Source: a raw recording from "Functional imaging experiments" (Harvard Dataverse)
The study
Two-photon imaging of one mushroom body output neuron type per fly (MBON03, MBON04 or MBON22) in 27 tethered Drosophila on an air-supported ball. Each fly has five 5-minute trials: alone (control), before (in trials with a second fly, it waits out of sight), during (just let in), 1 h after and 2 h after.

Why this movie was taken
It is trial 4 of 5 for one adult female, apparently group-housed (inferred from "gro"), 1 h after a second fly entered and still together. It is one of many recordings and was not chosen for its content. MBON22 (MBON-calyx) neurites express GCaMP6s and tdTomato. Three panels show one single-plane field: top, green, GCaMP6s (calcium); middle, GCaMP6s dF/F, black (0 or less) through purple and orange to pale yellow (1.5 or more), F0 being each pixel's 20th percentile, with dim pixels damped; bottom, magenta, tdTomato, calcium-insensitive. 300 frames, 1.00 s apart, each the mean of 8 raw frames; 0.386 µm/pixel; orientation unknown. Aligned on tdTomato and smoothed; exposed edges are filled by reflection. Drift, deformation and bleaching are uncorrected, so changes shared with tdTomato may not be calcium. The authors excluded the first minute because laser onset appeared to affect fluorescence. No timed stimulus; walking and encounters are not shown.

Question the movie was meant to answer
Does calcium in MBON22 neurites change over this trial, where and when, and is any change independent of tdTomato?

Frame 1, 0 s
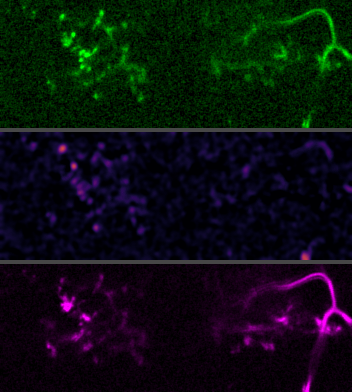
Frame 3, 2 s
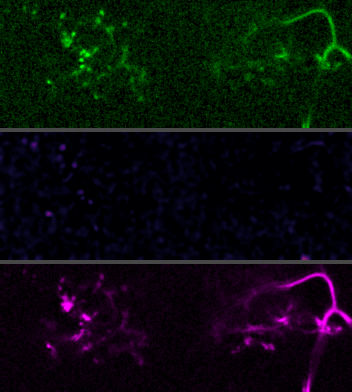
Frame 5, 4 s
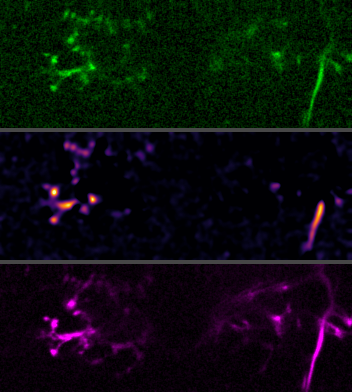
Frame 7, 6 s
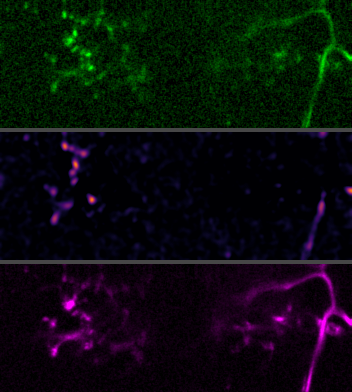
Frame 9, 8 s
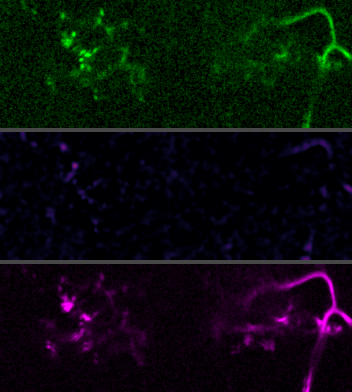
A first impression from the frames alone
The brain is displaced in depth with a near-regular 8-9 s rhythm. Frames: the kymograph of the side branch at the field's edge shows brief pulses through the trial, most evenly spaced from about 95-132 s and after 160 s. Contact-sheet frames at several shifts (4, 188, 240, 283 s) show the same process and outer branch filling in both indicators as the arch weakens, so the pulses are depth shifts. The notes found this fly's other trials slower and less regular. Established: adult Drosophila periodically reverse heartbeat direction, and gut, crop, abdominal and proboscis movements can be rhythmic, including proboscis extension in quiescent flies. Inference: a slow visceral, circulatory or proboscis cycle rather than walking may be moving the brain, which would make the imaging a record of body state. No body video exists here to choose between these.

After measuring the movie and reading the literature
Fly brain shifts rhythmically every eight seconds
In one five-minute recording from one tethered fly, the imaged part of the brain shifted sideways and in depth about every eight seconds, a rhythm not found in the same fly's four other recordings and whose cause is unknown.

What could not be tested comes first: no treadmill trace, body video, raw frame or second fly was available, so the cause of the movement is open.

The observation itself holds, in 1 of 5 movies of one fly. A depth trace from tdTomato alone pulses about every 8 s, with 27 of 36 intervals within 7-10 s. The spectral peak is at 8.3 s (0 of 2,000 surrogates) and the multi-lag autocorrelation is unmatched in 1,000 surrogates; a narrow-band test gives only p=0.04. The rhythm includes the first minute, and has a doublet near 80 s and a skipped beat near 140 s. The four other movies shift irregularly.

The pulses are movement. The reflection fill at the field's top edge grows in the same frames, showing in-plane shifts, and the outer arbor moves about 1.1 um relative to the other half. That suggests deforming tissue, though oblique neurites moved axially could mimic it. Green and red share the pattern (r=0.996), so the side-branch flashes in the dF/F panel are not evidence of calcium. Alignment and averaging can blur or mirror these shifts but cannot make neurites appear and vanish in both channels.

Jitter, a missed beat and absence in sibling trials argue against a hardware clock. I infer an animal-generated cycle. Published rates do not choose the organ: proboscis extensions in tethered flies are mostly under 1.8 s apart (PMC10881036), empty-crop contractions run 9 per minute (PMC5363830), and mosquito heart-reversal phases sum to about 6 s (PMC2944847). Walking is untested.

A by-product bears on the experiment's question. In this movie GCaMP/tdTomato is higher just before a shift than just after in 22 of 27 pulses; in tdTomato-matched frames green differs by 5% and red by 0 (p=0.007). With the windows fixed, two other trials agree (20/22 and 14/17 pulses) and two do not (19/28 and 15/28). My earlier pooled result overstated this, because windows were chosen afterwards. A faint green rise outside the neurites, position hysteresis and green absorption over the brain remain as alternatives to MBON22 activity.

The source paper was not found and the record does not mention the rhythm. Brain motion in behaving flies is ordinary; its 8 s regularity in one trial is a modest new case. Treadmill data, infrared video of proboscis and abdomen, volumetric imaging, other flies and a calcium-insensitive green control would decide.

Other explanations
1. Rhythmic walking or struggling: about 12%. Not tested. Seven coherent ACF cycles and brief pulses seem unusual for it (inference).
2. Stage, piezo, air-flow or scanner artefact: about 9%. For: period near 8 frames. Against: jitter, skipped beat, not in 4 sibling trials. Raw frames were not available.
3. Aliased ~1 Hz heartbeat or breathing: about 4%. Against: full-second averaging and 2-4-frame pulses.
4. Organs within the animal class, none decisive:
- Proboscis: extensions in tethered flies mostly <1.8 s apart, counted periodic if <6 s (PMC10881036); our cycle is slower.
- Crop: 9/min empty, 12.75-29/min at other volumes (PMC5363830); ours is about 7.4/min.
- Heart reversal: mosquito phases 3.96 + 2.30 s, with 2.83 s abdominal contraction periods (PMC2944847); other species.
5. Calcium as cause of the pulses: excluded as main cause, since tdTomato carries them.

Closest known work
Nearest opened: PMC10881036 (passages): tethered flies on a ball show periodic proboscis and antennal movements, commoner in sleep. Same: slow rhythmic body movement in a similar preparation. Differs: faster proboscis intervals, LFP, no brain displacement. Left as new: a brain displacement with an 8 s period in one trial of one fly.
Others opened (passages):
- PMC12188248: rhythmic proboscis extension in deep sleep; no brain displacement in the passages read.
- PMC5363830: crop contraction rates; no brain motion in the passages read.
- PMC2944847: mosquito heart reversal and abdominal contraction periods; other species.
- PMC6197219: large tissue deformation in two-photon VNC imaging; no rhythm in the passages read.
- PMC12214772: larval green/red ratio aligned to the brain-motion cycle; same analysis idea, crawling larvae.
- PMC6986700: activating calyx MBON lines suppresses proboscis extension; by activation only.
Wasserthal 2007 (Drosophila heartbeat reversal) was seen only as a citation.

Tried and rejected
- Mirror axis as an exact shift meter: score too low in most frames (top-edge median about 0.3); relative score only.
- Generality of the pre-movement ratio rise: withdrawn; 2 of 4 held-out trials fail.
- Narrow-band spectral test: only p=0.04 here, and 'alone' reaches p=0.045 at 7.1 s.
- Clock versus renewal: indecisive.
- Background: the green background mean varies by up to about 4% across the pulse-aligned frames with no clear phase pattern; the ratio effect persists without background subtraction.
- The green pre-minus-post map is faintly positive outside neurites too, which counts against a purely neuronal source.
- Predicting the ratio from tdTomato components failed (cross-validated R2 0.01), so that regression removes little.
- Duplicate frames: none; red saturation about 0.1%.

